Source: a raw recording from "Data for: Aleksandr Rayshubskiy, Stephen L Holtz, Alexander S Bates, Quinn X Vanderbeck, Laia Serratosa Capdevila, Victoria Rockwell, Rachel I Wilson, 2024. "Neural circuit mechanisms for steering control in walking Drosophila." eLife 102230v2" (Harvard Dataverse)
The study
The authors examine neural circuits for steering in walking Drosophila. This deposit holds 177 two-photon trials of the central complex from four experimental and four control flies. Labels suggest that puffs (presumably ATP) were meant to activate P-EN1 neurons through the channel P2X2 while E-PG compass neurons were imaged.

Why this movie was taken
It is one of the control trials, with P2X2 but no P-EN1 driver (inferred). The fly is alive, inferred to be tethered on a ball; walking is not shown. Top: green is channel 1 (inferred GCaMP6f in E-PG neurons), magenta the red detector (source unknown). Bottom: green dF/F of the same field, black-red-yellow-white for 0 to 1.0, against each pixel's 20th percentile. 250 frames, 0.242 s each, 0 to 60.5 s. Inferred puffs at 5.8, 11.7, 18.3, 25.1, 32.3, 45.8, 51.0 and 57.2 s. Each frame averages 3 volumes of 16 planes, so depths overlap. Smoothed, not motion corrected: brain movement can change dF/F, and in dim recordings scattered mottling is mostly noise. Neuropil, orientation and scale are not given.

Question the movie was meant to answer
Without the P-EN1 driver, does the green signal change over the trial, where, and does any change relate to the puff times?

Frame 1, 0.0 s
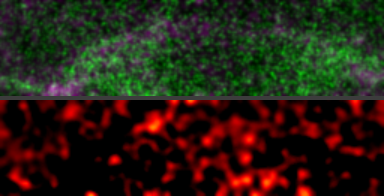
E-PG neurons are the fly's compass cells. In other work, each one links a wedge of the ellipsoid body to a glomerulus of the protocerebral bridge and the gall, and their calcium forms a single "bump" in the ellipsoid body, mirrored as one peak in each half of the bridge (PMC5440168). P-EN1 neurons combine that heading signal with turning signals and feed back to E-PG cells, shifted around the ring, so the bump moves as the fly turns. ATP would open P2X2 cation channels and depolarise P-EN1 cells, so the expected effect on E-PG cells is a displaced bump rather than a uniform rise. This control presumably lacks the driver, so ATP should find no P2X2 on P-EN1 cells; any puff-locked change would suggest leaky expression, native ATP sensitivity or brain movement, while the bump could still drift by itself.

The system has not yet met ATP, nearly 6 s before the first inferred puff. GCaMP is dim and diffuse, strongest in two broad patches flanking a weaker middle. These are probably two arms of the ellipsoid body seen obliquely and only partly in view: in other recordings from this deposit with the same layout, one bright patch occupies one arm at a time, as a single bump on a ring would. On that reading, a true bump here need not have a partner in the other arm, and may lie outside the field. The dF/F is scattered mottling, lowest over one of the arms. It is mostly noise, and no bump can be identified, which does not mean the compass is silent.

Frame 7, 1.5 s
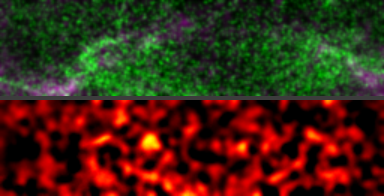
The E-PG population shows no clear calcium event in this interval, and ATP cannot be involved because the first inferred puff is still more than 4 s away. The inner part of one arm has strong dF/F patches at 1.2 and 1.5 s, but they change place from one frame to the next, as an earlier patch there did at 0.5 s. Active neurites should stay put, and in other work GCaMP6f takes a few hundred milliseconds to decay, so a real transient should usually linger in the same neurites. A brief E-PG fluctuation is possible, but noise explains these patches as well.

dF/F is also somewhat higher overall in the last two frames, including outside the arms, which argues against a compass bump. The arms' outer rims, visible in both channels, sharpen and blur repeatedly, so the brain is probably shifting slightly, perhaps as the fly moves. This flicker is the pre-puff baseline that any later response must exceed.

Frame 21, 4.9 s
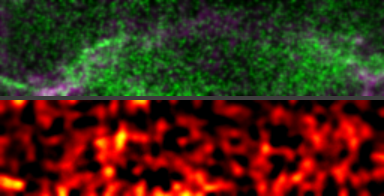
The E-PG population still shows no compass bump, all before the first inferred puff. dF/F falls around one arm from 2.7 s, reaches its low at 3.6 s, when the arm's interior is about 10% below its usual level, its rim about 24% below, and the tissue outside that arm is also nearly dark, and then recovers by 4.1 to 4.4 s. The other arm does not dip with it, so this is not a loss of signal across the whole brain. A bump leaving this part of the ring would lower one arm alone, but the dimming beyond the arm suggests a tilt or depth shift as well, and the two cannot be separated here.

The patch that stays put, at 4.4 and 4.9 s, lies on the inner end of the rim, which brightens as the signal returns. Another at 4.9 s follows a thin process beyond the same arm. In other recordings from this deposit, the rim and this kind of process light up together with the bump, so they are probably neurites, and their brightening may be calcium entry as well as refocusing. The pre-puff baseline therefore includes a one-sided dip and rebound lasting a second or two, so a similar swing after a puff would not by itself show an ATP effect.

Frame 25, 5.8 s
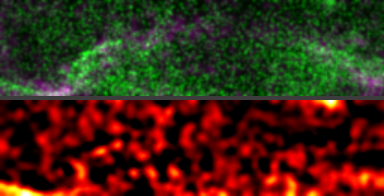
The E-PG population reaches the first inferred puff, at 5.8 s, with no identifiable compass bump. With that puff falling on the current frame, GCaMP has had almost no time to report any ATP effect, so this frame mostly closes the baseline.

Along one arm, dF/F traces the outer rim at 5.1 and 5.3 s and then breaks up by 5.6 s as the rim loses sharpness. Local calcium entry could do this, but brain movement carrying a bright edge across pixels fits better.

At 5.8 s the strongest signals lie outside both arms. The thin structure beyond that same arm, already raised at 4.9 s, brightens again, probably through refocusing. A compact spot at the field's edge, beyond the other arm, is also visible in the GCaMP channel. It may be a labelled cell body or neurite shifting into view, or a brief calcium rise. A faint trace there at 5.6 s argues against ATP as its trigger, though the puff time is only inferred.

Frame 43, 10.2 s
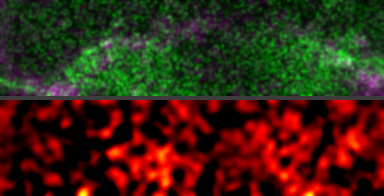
The E-PG population gives no clear response to the first inferred puff. If ATP were driving P-EN1 cells, E-PG activity should change place within about a second, as it does in recordings from this deposit where the driver is inferred to be present; yet at 6.6 and 7.3 s dF/F remains scattered, with brief patches that do not persist in the same neurites. This fits a control without the driver, though one puff in so dim a recording cannot exclude a small effect. The spot at the field's edge and the strong signal beyond one arm both fade by 6.6 to 7.3 s, so neither grew into a puff response.

At 10.2 s, dF/F is a little more concentrated within both arms than outside them, but the rise is only a few percent and one arm's rim has dimmed. Two arms of one ring should not carry the bump at once, so noise or a small depth shift explains this better than compass activity. Starting some 4 s after the puff, it is also too late for direct ATP gating.

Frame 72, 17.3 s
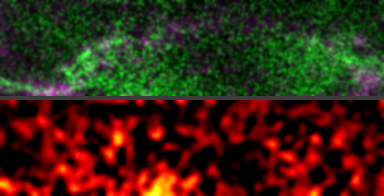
The E-PG population again gives no clear prompt response to ATP: around 1 and 2 s after the second inferred puff (11.7 s), at 12.6 and 13.6 s, dF/F is scattered and no stronger within the arms. The paired rise of 10.2 s had already broken up by 11.4 s, before that puff, so it was not a lasting bump.

At 15.3 to 15.8 s one arm dims together with its rim, which drops by about 30%, and with the thin process beyond it, while the brain image shifts slightly. The signal then rebounds: from 16.0 to 17.3 s that arm's interior stays about 6% above its usual level, with the strongest patch at its inner end against the field's edge, broader at 17.3 s. The other arm stays flat. A rise held in one arm for more than a second is what a weak compass bump on a ring could look like, partly in view, so this is the best candidate so far. The brain shift just before it means that labelled tissue returning to the focal depth could contribute. Starting more than 4 s after the puff, it is late for P2X2 gating.

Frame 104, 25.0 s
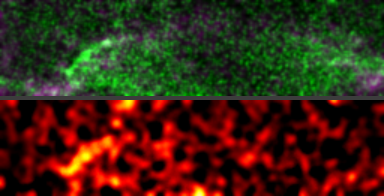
The E-PG population in one arm is already rising before the third inferred puff. The arm's interior brightens at 18.0 and 18.2 s, before the puff at 18.3 s, and stays up at 18.5 s, about 13% above its usual level, while the other arm hardly changes. ATP cannot have started this rise, and it is gone by 18.7 s. A brief pass of the compass bump through this part of the ring is plausible. By 19.9 s dF/F is scattered, so the puff brings no lasting response; the fall after it may be chance.

A weaker but longer rise follows. From about 22.8 to 24.7 s the same arm holds a modest elevation, about 6% on average and strongest toward its outer end and the field's edge, again with no change in the other arm. The brain also shifts slightly from 22.4 to 24 s, so movement may contribute. By 25.0 s the interior has fallen back and a continuous band follows the outer rim. The rim probably consists of neurites, so the band may be calcium lingering in a few cells, or refocusing. All of this precedes the next inferred puff at 25.1 s, so that puff cannot have caused it.

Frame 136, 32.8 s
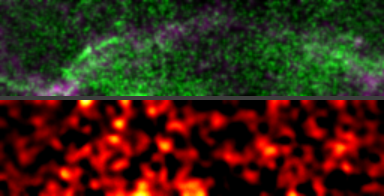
The E-PG population produces its clearest calcium event so far. From 27.9 s GCaMP climbs through the interior of one arm and its rim, peaks at about 29.2 to 29.4 s some 25% above the arm's usual level, and falls away by 29.9 s, with a smaller rebound around 30.4 s. The other arm dims very slightly meanwhile. A rise that builds over more than a second in one place, on one side only, is what a compass bump entering and leaving this part of the ellipsoid body would look like. It is probably a bump, or a spontaneous strengthening of one. At 29.2 s the whole rim and a short branch above it light up too, which fits activity spreading along neurites of the same cells. No matching change appears in the red channel and the brain image hardly shifts, so movement is a poor explanation, although a depth change confined to one side cannot be ruled out.

The rise begins almost 3 s after the fourth inferred puff (25.1 s), with only modest signal at 26.2 s, which argues against P2X2 gating. By 31.6 s dF/F is scattered. At 32.8 s, about 0.5 s after the fifth puff, no clear response is visible yet.

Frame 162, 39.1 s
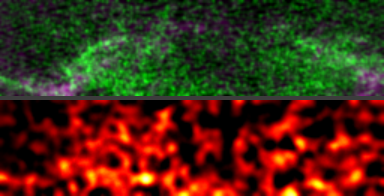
The E-PG population again gives no clear prompt response to ATP. At 33.3 to 34.0 s, about 1 to 1.7 s after the fifth inferred puff, the arm that was active at 29 s sits about 10% below its usual level. The other arm brightens for a single frame at 34.3 s. A bump pushed across the ring could look like this, but a real relocation should persist, and this is back to baseline a quarter of a second later, so noise is likelier.

The first arm shows a modest connected rise across its rim and nearby interior around 35.0 s, which has fragmented by 36.0 s. Between 36.4 and 37.5 s the brain makes its largest fast shift so far, yet neither arm brightens by more than a few percent. Sideways or up-and-down displacement alone therefore does not produce rises like the one at 28 to 29 s.

At 39.1 s both arms are raised by about 8 to 10% in one frame, while the tissue between them stays weak. A single bump on a ring should not fill both sides together, so a brief depth change or noise explains this better than compass activity. At almost 7 s after the puff, it is also too late for direct gating.

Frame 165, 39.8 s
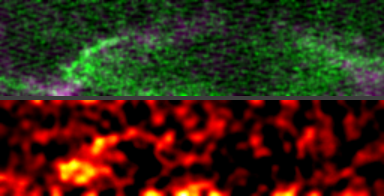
The E-PG population loses the paired rise of 39.1 s within about 0.25 to 0.5 s: one arm fades into scattered mottling, while in the other dF/F withdraws from the interior and gathers along the rim and at the outer end. So quick a loss confirms that the paired rise was not a settled compass state.

The surviving signal is more interesting. The rim is about 20% above its usual level at 39.4 and 39.6 s and about 27% at 39.8 s, when the signal also becomes compact and strong at the arm's outer end. Three successive frames in the same structure make a real calcium rise in a few E-PG neurites plausible. The rim is probably made of such neurites, since in other recordings from this deposit it lights up with the bump. Activity on one side only is what a single bump would give. The brain image hardly shifts over these frames, which weakens movement as the cause, although a change in depth could still sharpen the rim.

At 7.5 s after the fifth inferred puff and 6 s before the next, direct ATP gating is unlikely.

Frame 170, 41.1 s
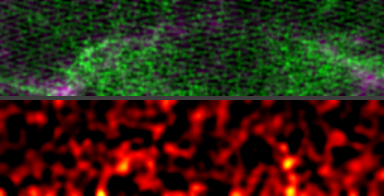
The E-PG population does not sustain the local signal at one arm's outer end. The compact patch of 39.8 s has mostly gone by 40.1 s, when the rim is still about 11% above its usual level, and the rim is back to baseline by 40.3 s. A step-down over about half a second is compatible with GCaMP6f decay after a brief calcium rise in a few neurites, so that reading stays open. The rim looks kinked at 40.3 s and then more diffuse, but the brain image shows no clear shift, and striped detector noise has grown over the whole field since about 39.5 s, which makes fine shapes unreliable.

No bump replaces it. Small patches appear in the other arm at 40.8 and 41.1 s, but they change place, and the modest interior signal in the first arm at 41.1 s is no larger than earlier flicker. With the last inferred puff almost 9 s past, this is probably ATP-independent baseline.

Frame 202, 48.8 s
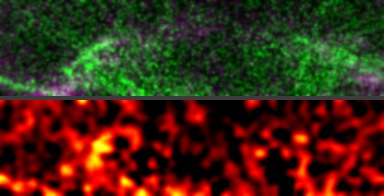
The E-PG population produces another probable calcium rise in one arm after the sixth inferred puff (45.8 s), but not a clear ATP response. Both arms are quiet at 44.9 s and again at 46.2 s, 0.4 s after the puff. From about 47.4 to 48.6 s the interior of one arm stays about 10% above its usual level while the other arm sits about 3% below. The strongest signal also moves: near the arm's inner end and the field's edge at first, mid-arm around 48 s, and at and just inside the rim by 48.8 s. Activity passing between neighbouring E-PG wedges, as a drifting compass bump would give, fits this one-sided, outward progress well, though the signal is weak. The thin process beyond the arm brightens at the end of it, as it does alongside the bump in other recordings from this deposit. The brain shifts slightly around 47.4 s, so movement may contribute to the start.

The rise begins about 1.5 s after the puff, early enough that a puff-related effect cannot be excluded. However, a weaker interior rise at 41.8 to 42.3 s had no recent puff, and earlier rises of this kind began before puffs or several seconds after them, so spontaneous drift of the bump is likelier.

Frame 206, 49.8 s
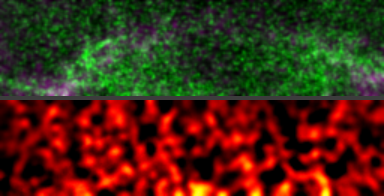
The E-PG population loses its candidate rise over about 0.75 s, 4 s after the sixth inferred puff and just over 1 s before the next. The arm's interior is already back to baseline by 49.1 s. The strong patch near the rim shrinks at 49.1 s, becomes a short streak along nearby rim at 49.3 s and is gone by 49.6 s. This stepwise loss is close to GCaMP6f decay, so a calcium rise in a few E-PG neurites remains the simpler reading.

The thin process beyond that arm flares at 49.1 and 49.3 s and drops at 49.6 s along with the rim signal. Shared timing could come from a depth change, but it is also what neurites of the same active cells would show, and the brain image moves little over these frames. The other arm gains only a brief rim patch at 49.3 s, which is probably noise.

At 49.8 s the strongest signal lies at the field's edge between the arms. That could be noise, or activity in a part of the ring that is barely in view.

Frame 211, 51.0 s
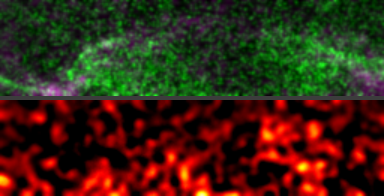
The E-PG population reaches the seventh inferred puff, at 51.0 s, without a settled compass bump. Because that puff falls on the current frame, everything here is essentially baseline.

One arm holds a modest dF/F rise from 50.1 to 50.5 s, at the rim's end nearest the thin structure beyond that arm and just inside it, and this breaks up by 50.8 s. Staying in place for about half a second is more like GCaMP6f kinetics than most earlier flicker, so calcium entry in a few E-PG neurites is possible. However, the rim sharpens and brightens over the same three frames and softens as the signal goes, so refocusing explains it equally well.

The other arm shows a looser cluster at 51.0 s. Patches appeared there at 50.3 s, weakened at 50.5 s and partly returned at 50.8 s, so this is probably continuing fluctuation. Since it was building before the puff, its persistence alone would not show an ATP effect.

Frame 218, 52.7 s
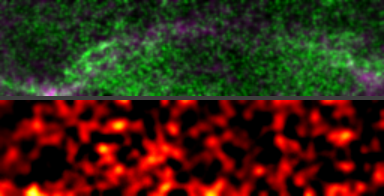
The E-PG population gives no clear calcium response in the 1.7 s after the seventh inferred puff (51.0 s), the window in which a substantial push from P2X2-driven P-EN1 cells should have moved the activity. The looser cluster in one arm at 51.0 s had mostly broken up by 51.3 s, so ATP did not sustain it and it was probably passing fluctuation.

In the opposite arm, dF/F follows the outer rim at 52.0 s, just as the rim becomes a crisp line in the GCaMP channel, and is largely lost at 52.2 s as the rim softens. So brief a flash suits slight refocusing or noise better than a large calcium rise. That arm's interior then begins to lift at 52.5 and 52.7 s, by about 5% in the second of these, while the other arm stays flat, so a weak E-PG rise may be starting. However, the brain image also shifts slightly from about 52.3 s, and similar patches lie outside the arm. With no prompt change, this fits a control without the driver, although a small effect could be hidden in the noise.

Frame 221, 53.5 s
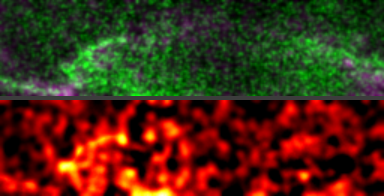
The E-PG population builds another candidate rise in one arm, 2.5 s after the seventh inferred puff. Individual patches change place between 52.7 and 53.2 s, but the arm's interior as a whole climbs steadily, from about 5% above its usual level at 52.7 s to about 11% at 53.5 s, so the weak signal of 52.7 s was the start of it. The other arm stays flat. By 53.5 s a continuous arc follows the rim, about 20% up, with further signal inside the arm and at the field's edge. Interior and rim rising together on one side resemble the event of 28 to 29 s at about half the size, and a weak compass bump passing through this part of the ring could produce it.

The rim also looks crisper and more angular over these frames, and the brain image shifts slightly until about 53.2 s, so movement may exaggerate the arc. The rise starts roughly 1.5 s after the puff and is still growing at 2.5 s, slower than a direct push from P2X2 would be expected to act, so spontaneous activity is likelier; a puff-related effect cannot be excluded from one case.

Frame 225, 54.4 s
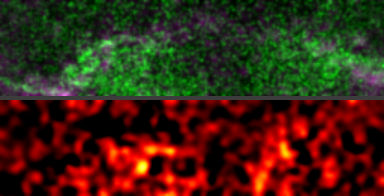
The E-PG population keeps part of its candidate rise. The strong patches inside one arm and at the field's edge break up at 53.7 s, and the rim arc shrinks to two patches and then scatters by 53.9 s, but the arm's interior as a whole stays raised, about 2% at 53.7 s and 6 to 7% from 53.9 to 54.4 s. The elevation has therefore lasted well over a second, longer than a flicker and long enough for calcium in E-PG neurites. The rim stays visible as a smooth line through 54.2 s without raised dF/F, so a crisp rim does not by itself create signal there.

At 54.4 s the first arm holds a connected cluster, and an oblique streak crosses the inner side of the other, with weak tissue between them. The other arm is raised by only about 4%, in this one frame, so the streak is probably noise rather than a second peak. At 3.4 s after the seventh inferred puff, this is late for P2X2 gating.

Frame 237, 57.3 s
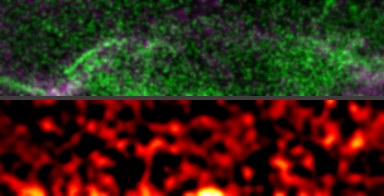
The E-PG population lets the rise in one arm run down. At 54.7 s that arm still holds strong patches, with its interior about 11% and its rim about 9% above usual, while the oblique streak in the other arm has gone. The signal then flickers, with the outer part and rim still raised at 54.9 to 55.2 s, and is scattered by 55.4 s. With its start near 52.7 s, this gives a weak, one-sided elevation lasting about 2.5 s, which a compass bump visiting this part of the ring could produce. The thin process beyond the arm brightens at 55.4 s, as the arm fades, and again at 56.9 s; refocusing, or calcium in different neurites, could explain this.

The eighth inferred puff (57.2 s) falls at about the current frame, too close to judge an ATP effect. A strong spot appears now at the field's edge between the arms, with no clear precursor in the same place. A similar edge signal at 49.8 s came more than 1 s before a puff, so this one is probably also noise or movement unless it persists.

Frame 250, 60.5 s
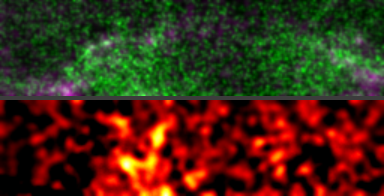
The E-PG population ends the trial with a candidate calcium rise too brief to test, and without a clear ATP response. At 57.8 s, about 0.6 s after the eighth inferred puff, one arm is up about 9% and the other only slightly, at the right time for an ATP effect. However, it is scattered by 58.3 s and resembles earlier unlinked swings. The edge spot of 57.3 s is gone by 57.8 s, so it was probably noise or movement.

At 60.5 s, strong connected signal fills one arm's interior, about 16% above usual, after only weak patches at 60.0 s. A compass bump arriving at the inner part of the arm is possible. However, this is a single frame, and from about 58.5 s the brain has been displaced slightly from its usual position, while the rim and the thin process beyond it have dimmed, the process by about a third. Movement that brings other tissue into view is therefore at least as likely. The recording stops before persistence can be tested.

Across eight puffs, the pattern of activity changes no more after puffs than at random times, which fits a control without the driver, although small effects could be hidden.

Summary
E-PG neurons carry the fly's heading signal. In other work, they hold one activity bump in the ellipsoid body, mirrored in each half of the protocerebral bridge (PMC5440168), and P-EN1 feedback shifts it during turns. Without the P-EN1 driver, ATP should find no P2X2 on those cells.

Here GCaMP is dim, strongest in two broad arms. They are probably two sides of the ellipsoid body seen obliquely, because in other recordings from this deposit with the same layout a single bright patch occupies one arm at a time. Most single-frame mottling is noise, but one arm as a whole rises and falls over seconds while the other stays nearly flat. The clearest event runs from 27.9 to 29.6 s and peaks about 25% above that arm's usual level, across interior and rim, like a weak bump passing through. Smaller rises in the same arm come at 16.0 to 17.3 s, 18.0 to 18.5 s, 22.8 to 24.7 s, 47.4 to 48.6 s (moving outward along the arm) and 52.7 to 55.2 s, with a rim-only rise at 39.4 to 40.1 s. The rise at 60.5 s is a single frame with the brain displaced. Rises in both arms together, at 10.2 and 39.1 s, last only a frame or so and are probably noise or depth changes. Slight brain shifts occur, chiefly at 5.1 to 6.3, 22.4 to 24, 36.4 to 37.5 and 58 to 60.5 s, but correcting for in-plane shifts leaves the arm's signal unchanged.

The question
The GCaMP signal does change, mainly as rises of one to two and a half seconds in one arm, but with no repeatable relation to the puffs. The 18 s rise starts before its puff, the 28 s rise begins almost 3 s after one, and those at 47.4 and 52.7 s begin about 1.5 s after theirs. Across the eight puffs, the pattern of activity changes no more afterwards than at random times. The same comparison picks up a clear relocation of the bump after puffs in two flies inferred to carry the driver, within about a second in one of them. The movie therefore argues against a large, prompt ATP effect in this control. Its dimness, the part of the ring out of view and the inferred puff times could still hide a small one.

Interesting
First, the rises favour one arm. A single bump on a ring should be one-sided at any moment, but over a minute of turning it should also visit the other arm. The heading may have stayed within a limited range, the bump may have spent much of its time outside the field, or the other arm may be imaged at a poorer depth. I am fairly confident the asymmetry is real, less so of its cause. Plane-by-plane imaging of the whole ring with simultaneous ball tracking would test it.

Second, the rim of the active arm brightens with its interior and sometimes alone, and the thin process beyond it flares late in the 48 s rise. In other recordings they light up with the bump, so they are probably neurites of the active cells. The red detector's signal forms a separate band along the upper border of both arms that does not follow these rises; sheath or tracheal autofluorescence is a guess. Sparse labelling of single E-PG cells, and imaging flies without GCaMP, would help.

Third, the brain shift at the first puff begins about 0.6 s before the logged pulse, so it is probably the fly's own movement rather than a reaction to the puff. The timing of the pulses is itself inferred, so confidence is moderate. Aligning motion estimates with ball tracking and vehicle-only puffs would test it.

